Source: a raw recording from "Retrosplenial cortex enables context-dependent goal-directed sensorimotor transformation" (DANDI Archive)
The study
Thirsty head-fixed mice lick for water after a brief whisker deflection, rewarded in only one of two alternating background noises; licking after a 10 ms tone is always rewarded. The authors ask how context changes cortical activity from sensation to movement.

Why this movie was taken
It is one of many sessions combining imaging with a blue laser aimed at one cortical site per trial, to excite inhibitory neurons (VGAT-ChR2, inferred); this excerpt was not chosen for its content. Awake mouse PB185, jRGECO1a: brighter means more population calcium, but blood volume also alters brightness, and a bright spot under the laser is a light artefact. One widefield dF/F panel through the skull, left dorsal cortex: anterior right, lateral up, midline at the bottom; top right corner outside the brain. Pixels 27.8 µm; single cells unresolved. Five raw frames are averaged per frame (0.1 s). Four 5 s trials are joined, so the picture jumps at 5, 10 and 15 s. Laser 1 s from each onset (% from left, top): 1 s tone, pink noise (whisker unrewarded), laser (27,31), lick ~1.5 s, water; 6 s whisker, (61,60), lick ~6.7 s, no water; 11 s tone, control site off the left edge, lick ~11.5 s, water; 16 s no stimulus, brown noise (whisker rewarded), (49,89), no lick. No haemodynamic or motion correction.

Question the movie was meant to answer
Does cortical brightness change around stimulus, laser and licking, where and when, and does it differ between trials?

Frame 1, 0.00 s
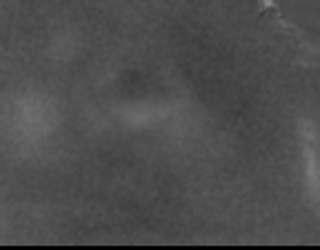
The dorsal cortex of the left hemisphere is a sheet of connected areas, seen here through the skull: visual areas lie posteriorly, whisker and other body-touch areas centrally and laterally, and motor and frontal areas anteriorly. Excitatory neurons carry signals between these areas, while local inhibitory neurons limit their firing. When neurons fire, calcium enters and jRGECO1a brightens, so each pixel sums many cell bodies and much neuropil, and the indicator's decay outlasts the spikes. From other work, a whisker deflection first excites barrel cortex and then motor areas, and licking recruits tongue and jaw motor cortex and often activity across most of the dorsal surface. The experiment asks how context gates that path, using the laser to drive inhibitory neurons and silence one site.

The mouse is now waiting in pink noise, 1 s before the tone and laser. Its cortex is not uniformly quiet: a diffuse posterior patch, probably visual cortex, and a central band, probably somatosensory, are slightly brighter than their surroundings, with a darker spot just lateral to the band. Such weak, broad patterns fit ongoing activity in an awake animal, perhaps with small movements, but blood volume could contribute. The streak at the anterior edge may be vascular or movement-related rather than neuronal.

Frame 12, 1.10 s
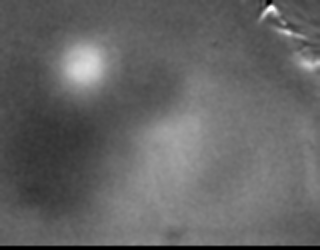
The cortex becomes active before any cue. By 0.9 s medial central cortex, probably limb and trunk somatosensory areas, has brightened strongly together with posterior cortex. This precedes both tone and laser, so it is spontaneous, probably driven by a body movement: the anterolateral brain edge starts to shift at 0.7 s, which also means motion may add to the signal.

After onset at 1 s the pattern reorganises. The intense round posterolateral spot is laser light, not firing. Medial to it, posterior cortex, probably visual and perhaps retrosplenial, falls from bright to darker than at the start within 0.2 s, while central activity persists and anterior, presumably motor, cortex brightens moderately before the lick.

The posterior drop fits driven inhibitory neurons silencing local cells and withdrawing excitation from connected areas. It begins in the first 0.1 s of laser, and its distance from the spot, about 1.5 mm, is no objection: in VGAT-ChR2 cortex silencing spreads further than the light, over a millimetre or more (PMC6892606). The end of the spontaneous peak just before it, or motion, could still contribute. The anterior rise could reflect the tone, preparation to lick or the ongoing movement.

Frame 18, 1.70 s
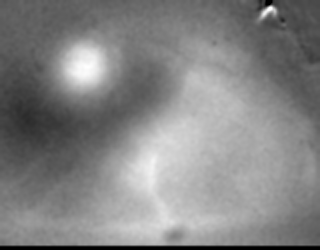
Frontal and central cortex ramp up together as the mouse goes from hearing the tone to licking. Most of the rise comes by 1.3 s, before the lick at about 1.5 s, then nearly levels off, and anterior cortex, probably including tongue and jaw motor areas, brightens again by 1.7 s. The early part probably reflects the tone and lick preparation; the later part fits tongue movement, its sensory feedback and possibly water. The earlier body movement may still contribute.

Cortex beside the laser does not join in. A dark crescent hugs the spot's medial and anterior sides. Its posterior part, probably visual cortex, stays below its level before the laser, as expected if driven inhibitory neurons hold excitatory cells down; in laser-free lick trials of this mouse posterior cortex first rises instead. Its anterior arm, probably in or near barrel cortex, is weaker evidence, because that strip also lags behind its neighbours in laser-free licks. Farther medially, posterior cortex recovers while the laser is still on, so that part of the earlier drop was probably not sustained silencing.

A thin, vessel-like line sharpens within medial central cortex, and the anterolateral edge shifts again at 1.7 s, so blood volume and motion probably add to the signal.

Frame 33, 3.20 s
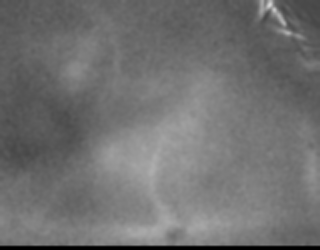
The cortex finishes its response to licking and reward, then quiets, but not smoothly. Between 1.7 and 2.0 s medial central cortex, probably limb and trunk somatosensory and neighbouring motor areas, brightens further, together with cortex along the midline. This follows the lick, so it fits continued licking, body movement and arousal around the water better than the tone. It holds to about 2.3 s, then fades over about a second, medial central cortex last. The vessel-like line and midline flare with it, so vascular or motion signals probably contribute.

Posterior cortex escapes suppression once the laser stops: the dark crescent is still deep at 2.0 s but nearly gone by 2.2 s, which strengthens the case for driven inhibition, although scattered laser light ending could also shift the signal. The weak spot left at the site fades slowly, perhaps jRGECO1a photoswitched by blue light, or rebound firing.

Posterior cortex, probably visual, then surges to a strong focus at 2.9 s and falls back by 3.2 s. Coming 0.8 s after release, with the edge shifting again and anterior cortex briefly brightening, it is more likely a new burst with movement than immediate rebound. By 3.2 s posterior cortex dims without laser, so spontaneous swings can resemble mild suppression.

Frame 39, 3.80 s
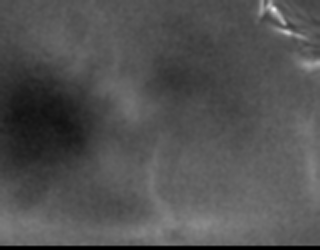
The cortex falls out of its reward-related activity unevenly, with separate areas quieting at different moments. Medial central cortex, last to fade after licking, loses most of its remaining brightness by 3.6 s. Posterior cortex, probably visual, darkens from 3.3 s, spreads its dip anteriorly and deepens sharply at 3.8 s. A second dark patch appears in anterolateral cortex from 3.6 to 3.7 s, while a small area between the two, probably in or near barrel cortex, stays or becomes relatively bright.

No laser is on, so this is probably a spontaneous drop in excitatory firing as movement and arousal wane. A delayed rise in blood volume after the activity could add a slow darkening, but is less likely to explain the last abrupt step or the retrosplenial-like strip beside the midline, which darkens, partly lifts and darkens again within 0.3 s.

The previous note said spontaneous swings resemble mild suppression; this one is deep, weakening the case that the crescent was purely laser-driven.

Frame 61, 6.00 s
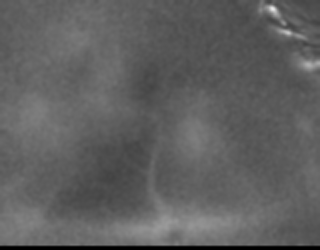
Posterior cortex, probably visual, recovers from its deep dip between 3.8 and 4.2 s, and anterolateral cortex follows by 4.5 s. Recovery this fast, with no laser on, fits excitatory firing resuming after a brief spontaneous pause and argues against slow blood-volume change as the main cause. Activity then shifts among areas: a small site in or near barrel cortex brightens at 4.5 s while posterior cortex near the midline is dimmer, and a broader centrolateral patch is bright at 4.9 s. No stimulus explains these; whisking or other small movements may.

At 5 s a new trial begins, so changes across the cut are not responses. Before the whisker cue, centrolateral cortex is weakly bright at 5.3 s, darker by 5.6 s and bright again at 5.8 to 5.9 s, again ongoing fluctuation.

At 6.0 s, as whisker stimulus and laser begin, about two fifths of the cortex drops by 1% or more within 0.1 s, most in centrolateral cortex but also anteriorly and posteromedially. So broad a fall in the first 0.1 s of laser probably includes driven inhibition, although the preceding burst may also be ending. The faint medial central glow sits near the laser site and may be light rather than firing. Barrel cortex shows no clear response yet.

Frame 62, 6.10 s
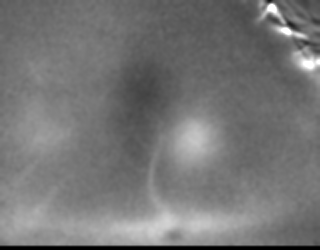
Most of the dorsal cortex becomes more active in the first 0.1 s after the whisker cue, but a central patch posterolateral to the laser does not join in. Posteromedial cortex, probably visual and retrosplenial, loses its dip while the laser is on, so inhibition did not last there; widespread drive from the cue or a movement may have overcome it. The central patch, probably somatosensory and including part of barrel cortex, was bright just before the laser, fell with its onset and now stays dark over a wider area. Driven inhibitory neurons are probably withholding excitation there, although its centre lies about 2 mm from the spot and an ongoing fluctuation is not excluded.

No distinct bright focus marks a barrel cortex response to the whisker deflection. In another session of this mouse, with the laser aimed off the cortex, a focus appeared close to this patch about 0.1 s after the same cue, so here the response may be suppressed; similar foci also arise spontaneously. The glow in medial central cortex, now a strong round spot, is confirmed as laser light.

Because the midline and vessel-like line brighten as the anterolateral edge shifts, movement and vascular signals probably contribute to the widespread rise. It precedes the lick by about 0.6 s.

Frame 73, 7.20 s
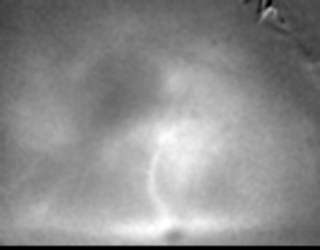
Suppression near the laser holds through the lick and then breaks when the laser stops. The general rise reaches posterior and frontal cortex by 6.3 s. The central patch, probably somatosensory, instead deepens and widens to about 6.8 s and stays dark at 7.0 s. Such persistence favours driven inhibitory neurons withholding excitation over a passing fluctuation, though the patch lies beside the spot rather than under it.

Around the unrewarded lick at about 6.7 s, no clear new surge appears in frontal or medial central cortex, unlike in the tone trial. With the laser off, brightness rises across central and frontal cortex within 0.1 s, and by 7.2 s medial central cortex is strongly bright. Losing laser light cannot brighten tissue, so this is probably rebound firing, which follows a second of photoinhibition in other work (PMC6892606), or lick-related activity released from inhibition, without water. The dark patch rises with the rest, back to about its level before the laser; it still looks dark only because its neighbours glow more. A release this sharply timed is strong support for driven inhibition.

The anterolateral edge shifts again and the vessel-like line flares, so movement and blood volume probably contribute.

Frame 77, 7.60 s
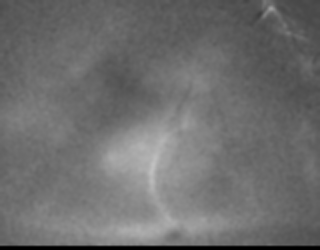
The burst that followed laser offset fades within about 0.4 s over most of the cortex, and its centre shifts backward. Frontal cortex and the midline dim first, by 7.3 s. Tissue around the former laser site, probably limb somatosensory and adjoining motor cortex, then fades, while medial central cortex just posterior to it, probably trunk or hindlimb somatosensory, holds or brightens to 7.4 s and is the last area left glowing at 7.6 s. The early loss at the site fits a brief rebound once inhibitory neurons stop being driven; the posterior remainder may be body-movement feedback. After the rewarded lick the fade took about a second, so missing water and consummatory licking could explain this shorter response, though the laser sites also differ.

The formerly suppressed patch is no longer silenced: it peaks at 7.3 s, above its level before the laser, then dims along with everything else. What still looks dark is tissue slightly posterolateral to it that rose less than its glowing neighbours. A lateral strip, perhaps secondary somatosensory or auditory cortex, brightens weakly around 7.3 to 7.4 s.

The vessel-like line outlasts its surroundings, supporting a vascular component.

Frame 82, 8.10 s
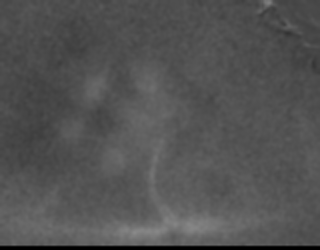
The cortex moves from a fading post-lick glow into a quieter, patchier state. Medial central cortex, probably trunk or hindlimb somatosensory, dims steadily and is nearly level with its surroundings by 8.0 s, as expected when firing and movement wane and jRGECO1a decays. Frontal cortex dims too, and the vessel-like line weakens in parallel, so blood volume or motion may share in the fall.

Posterolateral cortex, probably visual, then darkens abruptly at 8.1 s, while small separate foci stand out in front of it. One appears centrally at 8.0 s; others, perhaps in or near barrel cortex, emerge at 8.1 s, and the most medial is a remnant of the earlier glow. Their separation suggests local populations still firing, or newly active, as their neighbours quiet. They lie partly within the former dark patch, so its cells were not lastingly silenced.

A posterior drop beside a bright small area also followed the rewarded lick, so it probably reflects a recurring network state requiring neither water nor a particular laser site.

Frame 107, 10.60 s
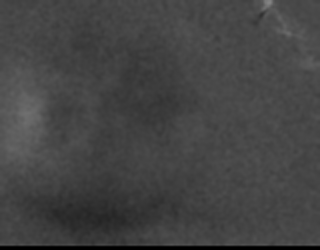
With no stimulus or laser acting, the cortex moves through spontaneous states, and its posterior part swings most. A posterior patch, probably visual cortex, is low from 8.2 to 8.5 s and recovers by 8.9 s. Activity then rises broadly to a peak near 9.2 s, with brighter posterior and medial central areas. At 9.7 s the posterior focus has gone and a strip beside the midline, probably retrosplenial, is briefly dark, while centrolateral, probably somatosensory, and frontal cortex stay bright to 9.8 s. The anterolateral edge shifts markedly at 8.9 s, before this rise, so a body movement may have driven it, with some motion or blood-volume signal added.

A new trial begins at 10 s, so the change across the cut is not a response. It opens in the middle of a strong burst in centrolateral cortex, probably in or near barrel cortex, beside an active posterior area. The burst fades from about 7% above baseline to just below it by 10.4 s, so touch cortex can fire and fall quiet this fast without a laser. The vessel-like line is not visible, which favours firing over a vascular signal. By 10.6 s a far posterior glow is left, while cortex beside the midline, probably retrosplenial, turns dark. The tone and control laser come only at 11 s, so this decline is the ongoing background against which any response must be judged.

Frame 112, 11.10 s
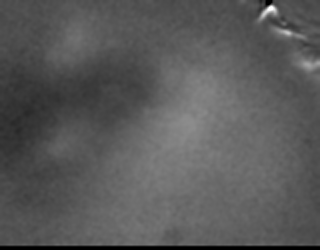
Spontaneous activity gives way to a broad rise as the tone arrives. The retrosplenial-like dip beside the midline deepens at 10.7 s. By 10.9 s a larger dip covers posterolateral to central cortex, then mostly lifts by 11.0 s, flanked in front by small foci probably in somatosensory cortex. With no laser on before 11 s, this again fits a brief pause in excitatory firing.

The anterior foci merge at 11.0 s, and by 11.1 s central, medial and frontal cortex brighten together, about 0.4 s before the lick. The tone and lick preparation may drive this, but it grows from activity preceding the tone, and the anterolateral edge shifts sharply, so movement probably contributes. A posterolateral focus, clear from 11.0 s, could be auditory cortex, although it is faintly visible at 10.9 s.

Far posterior cortex falls while anterior cortex rises, as in the first tone trial. The laser is aimed just off the posterior edge, but this does not make it a clean control for that tissue: in other sessions, including other mice, posterior cortex also darkens during such pulses. Stray light may still drive inhibitory neurons there, so the fall could be weak inhibition, a reaction to the flash, or ongoing fluctuation.

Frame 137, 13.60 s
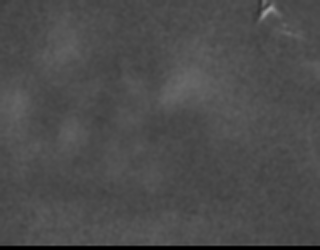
The cortex completes a second rewarded tone-and-lick response, and it closely repeats the first. By the lick at about 11.5 s, a band from medial central cortex, probably limb and trunk somatosensory, to anterolateral cortex is strongly active and frontal cortex is raised, fitting lick preparation, tongue movement and sensory feedback. At 11.8 to 11.9 s frontal cortex remains active but the medial central part has dimmed; the sharp vessel-like line and midline suggest vascular or motion signals. Medial central cortex brightens again from 12.0 s and is still bright at 12.4 s as frontal cortex quiets, probably body movement or continued licking, then fades by 13.2 s. Weak separate foci follow, one probably in or near barrel cortex.

Posterior cortex, probably visual, is near baseline at the lick, deeply dark from 11.8 to 12.0 s, and lifts in the 0.1 s after the laser pulse ends. Licking alone is an unlikely cause, because in this mouse's laser-free licks posterior cortex first rises. The pulse is aimed off the imaged cortex, but stray light may reach this nearby edge, so driven inhibition remains possible, as does a spontaneous dip. The late medial central brightening shows that such a surge can follow a lick without a laser at a central site, so the surge at 7.2 s need not have been pure rebound.

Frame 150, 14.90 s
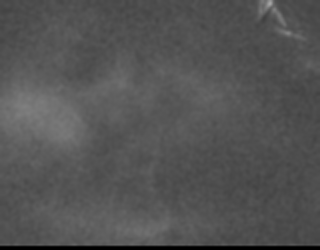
With the lick response over and no laser on, the cortex cycles through spontaneous patterns in which posterior and central areas part ways. Posterior cortex, probably visual, dims at 14.0 s, then grows into the strongest patch by 14.9 s. Centrolateral cortex, probably in or near barrel cortex, fades and re-forms as a crescent at 14.2 s alongside a posterolateral focus, perhaps auditory; both weaken by 14.9 s.

Central cortex, probably limb somatosensory with adjoining motor areas, dips at 13.8 s and much more deeply at 14.5 s, largely recovering within 0.1 to 0.2 s. So brief a dip fits a local pause in excitatory firing better than blood volume. The anterolateral edge shifts by 13.8 s but then changes little, making motion an unlikely cause of the later dip.

This dip is a poor match for the patch that darkened during the whisker trial's laser: that one lay more laterally, stayed dark for the whole second of light and lifted as it ended. Spontaneous pauses are therefore common here but usually shorter. Posterior cortex is now rising, so its earlier post-lick drops were not a fixed sequel to reward.

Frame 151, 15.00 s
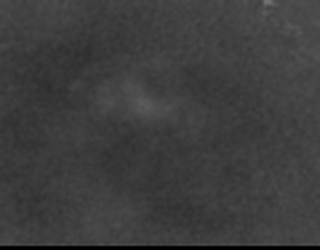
A new trial begins here, in brown noise, so the loss of the posterior patch, probably visual cortex, is a cut between trials and not cells falling silent within 0.1 s. The lower overall brightness need not mean less firing either, since the dF/F baseline may be set separately for each trial.

Within this frame, the cortex is fairly even, with one weakly active central to centrolateral band, probably somatosensory and perhaps including part of barrel cortex. With no whisker deflection, tone or laser yet, this is probably ongoing activity, possibly feedback from small whisker or limb movements. A similar central band with a darker spot lateral to it opened the first trial, in pink noise, so this pattern is not evidence of a context effect. The quieter anterolateral edge suggests little movement at this moment.

This state, with posterior cortex quiet, is the starting point for judging the laser at 16 s, when no stimulus is given.

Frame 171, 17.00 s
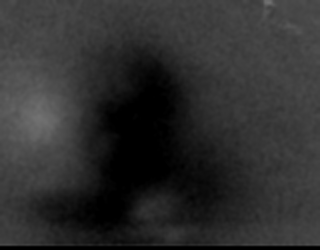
Laser onset throws much of the cortex into the deepest silence so far, with no stimulus or lick. An arc of centrolateral and posterolateral areas is active at 15.3 to 15.7 s but largely fades by 15.9 s, when posterior cortex is already dim. In the first 0.1 s of laser, at 16.0 s, brightness then falls across most of the cortex, and by 16.1 s about half of it has dropped by at least 1.5%. The small glow near the midline marks the laser, with dark tissue on both sides of it. The suppression reaches the bottom of the recorded range, so its full depth is unknown, and it lasts to 17.0 s. No earlier dip covered more than about a tenth of the cortex this deeply. Onset, duration and spread fit driven inhibitory neurons silencing nearby cells and withdrawing excitation from connected ones. The anterolateral edge barely shifts, so motion is an unlikely cause.

Within this silence a centrolateral site, probably in or near barrel cortex, escapes briefly: its focus flares at 16.3 s, then goes dark by 16.7 s, as suppression spreads laterally. It lies nearly 4 mm from the laser, so it may be a spontaneous burst or a reaction to the flash. A barrel-like focus therefore cannot by itself signify a whisker response. Posterior cortex, probably visual, meanwhile swings from dim at 16.0 s to bright, so suppression is not global.

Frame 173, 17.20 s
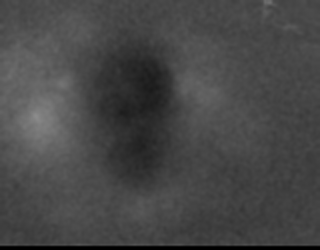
The cortex resumes activity as soon as the laser stops. The silenced area shrinks from about a third of the cortex at 17.0 s to a tenth by 17.1 s. Medial tissue just anterior to the site lightens almost fully in that time, and the posterior midline strip, probably retrosplenial, follows by 17.2 s. This speed fits excitatory firing returning once inhibitory neurons are no longer driven. The steady anterolateral edge argues against motion, and blood volume is too slow. Spontaneous dips have also ended this fast, but here both the start and the end of a second-long silence match the light, which makes driven inhibition much the best explanation.

The lateral part, in central to centrolateral cortex, recovers only partly. A small focus within it at 17.1 s is dark again by 17.2 s, perhaps a brief local burst. Such uneven recovery suggests that an ongoing pause, or slow return of excitation from connected areas, also contributes there.

Probable visual cortex stays active, and a weak area appears just anterior to the dark patch. No strong rebound follows at the laser site, so the burst at 7.2 s may have depended on licking or movement, though the sites differ.

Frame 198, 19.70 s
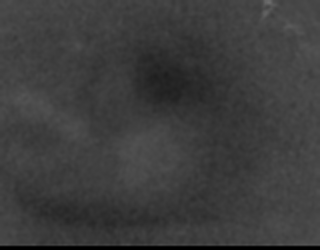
With no laser, stimulus or lick, somatosensory cortex alternates between bursts and pauses. The central silence left by the laser lifts almost completely by 17.3 s, with posterior and anterolateral neighbours bright, so it did not outlast the light by more than about 0.3 s. A new, smaller centrolateral dip at 17.5 to 17.7 s is almost gone by 18.0 s. Centrolateral cortex, probably in or near barrel cortex, becomes active at 18.4 s and by 18.9 s shows two foci with a quiet gap between them. The anterior one turns dark by 19.0 s, while the posterior one grows into a strong burst by 19.3 s. By 19.7 s much of the burst site is dark too, as medial central cortex brightens weakly. Local excitation followed by recruited inhibition or synaptic fatigue could produce this alternation. A barrel-like burst and local pause therefore need no laser, but this pause is far shallower and smaller than the silence at 16.0 to 17.0 s.

The posteromedial strip, probably retrosplenial, darkens deeply at 18.0 s, recovers by 18.4 s and dips again at 19.7 s. Deep spontaneous dips thus occur there too, though narrow and brief.

The anterolateral edge shifts from 17.6 s and the vessel-like line turns dark, so small movement or blood volume may contribute, but neither readily explains such local reversals.

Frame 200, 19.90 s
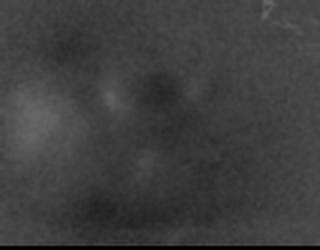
Probable visual cortex becomes active as the touch areas stay patchy, again with no stimulus, laser or lick. An oblique posterior band at 19.7 s grows by 19.8 s into a broad patch, which strengthens medially by 19.9 s. Beside the silenced burst site, probably in or near barrel cortex, a small focus appears posteriorly at 19.8 s and another, fainter, anteriorly at 19.9 s as the dark area shrinks. Perhaps neighbouring populations fire while the burst cells remain inhibited or fatigued. Medial central cortex loses its weak glow by 19.8 s, leaving a small focus, and a posterolateral area darkens.

The probable retrosplenial strip stays dark although its posterior end lightens, so this is not a uniform posterior rise. The anterolateral edge shifts slightly, too little to explain separate foci.

Such rapid spontaneous reorganisation means that a small or brief local change near a cue or laser cannot be assigned a cause from one trial, and context effects cannot be judged here. It does not match the silence of 16.0 to 17.0 s, which was several times larger, lasted a second and began and ended with the light. That silence and the broad rise around both rewarded licks are the clearest event-related changes.

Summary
The dorsal cortex works as linked areas in which excitatory neurons pass signals on and inhibitory neurons restrain them; jRGECO1a reports the summed calcium. In both rewarded tone trials, central and frontal cortex became broadly active around the tone and lick (about 1.1-2.2 s and 11.1-12.4 s), then mostly quieted by 3.2 and 13.2 s. Each rise began before or at the cue, so movement probably contributed. In the whisker trial, activity rose broadly at 6.1 s and medial central cortex flared at 7.2 s after laser offset, but was fading by 7.6 s, without water. The clearest laser effect came with no stimulus or lick: at 16.0 s much of the cortex fell dark in the first 0.1 s of light, stayed so for the full second and mostly recovered by 17.1-17.2 s. A central patch behaved similarly at 6.0-7.1 s. This fits driven inhibition spreading beyond the light. Between events the cortex was never still: probable visual cortex swung between dips (3.8, 8.1 s) and strong activity (2.9, 14.9, 19.9 s), and probable barrel cortex burst and fell quiet without laser (10.0-10.4, 19.3-19.7 s).

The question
Partly. Brightness changes around cue and lick, mainly in medial central and frontal cortex (1.3-2.2, 11.1-12.4 s), and the trial without stimulus or lick lacks this broad, lasting rise. The unrewarded whisker trial's late flare (7.2 s) is shorter, but cue, reward and laser site all differ. Brightness does change with the laser: about 26-51% of the cortex was deeply dark only at 16.0-17.0 s, against at most a tenth at any other time, and similar dark surrounds appear at laser sites in other mice. Weaker darkening beside the laser at 1.1-2.0 s is less certain, given laser-free dips at 3.8 and 10.9 s. No distinct barrel response follows the whisker cue (6.0-6.1 s), perhaps because that cortex was suppressed. Context cannot be judged: each cue-context-laser combination appears once, and motion and blood volume are uncorrected.

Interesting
1. Probable barrel cortex burst, then went quiet or dark within about 0.4 s, twice with the laser off (10.0-10.4, 19.3-19.7 s). Recruited inhibition or synaptic fatigue could do this. The sequence is clear; its cause is uncertain. Test: record local excitatory and inhibitory spiking while filming whiskers.

2. Probable visual cortex darkened even when the laser was aimed off the cortex (11.8-12.0 s) and lifted as the pulse ended (12.1 s). Stray light may drive inhibitory neurons at the nearby posterior edge, or the mouse may react to the flash. Confidence is moderate: similar darkening follows off-cortex pulses in other sessions, and laser-free licks of this mouse begin with a posterior rise, but spontaneous dips occur. Test: move or shield the control beam, and repeat in jRGECO1a mice without ChR2.

3. A vessel-like line and the midline brightened around licking and movement (2.0, 7.2 s), were still visible at 8.1 s, and were absent at 15.0 and 19.9 s. Vessel diameter, blood volume or displacement may follow arousal or movement. I am fairly sure it is not purely neuronal, since similar lines and the midline brighten around licking in a calcium-insensitive control mouse. Test: add reflectance imaging with pupil and body video.

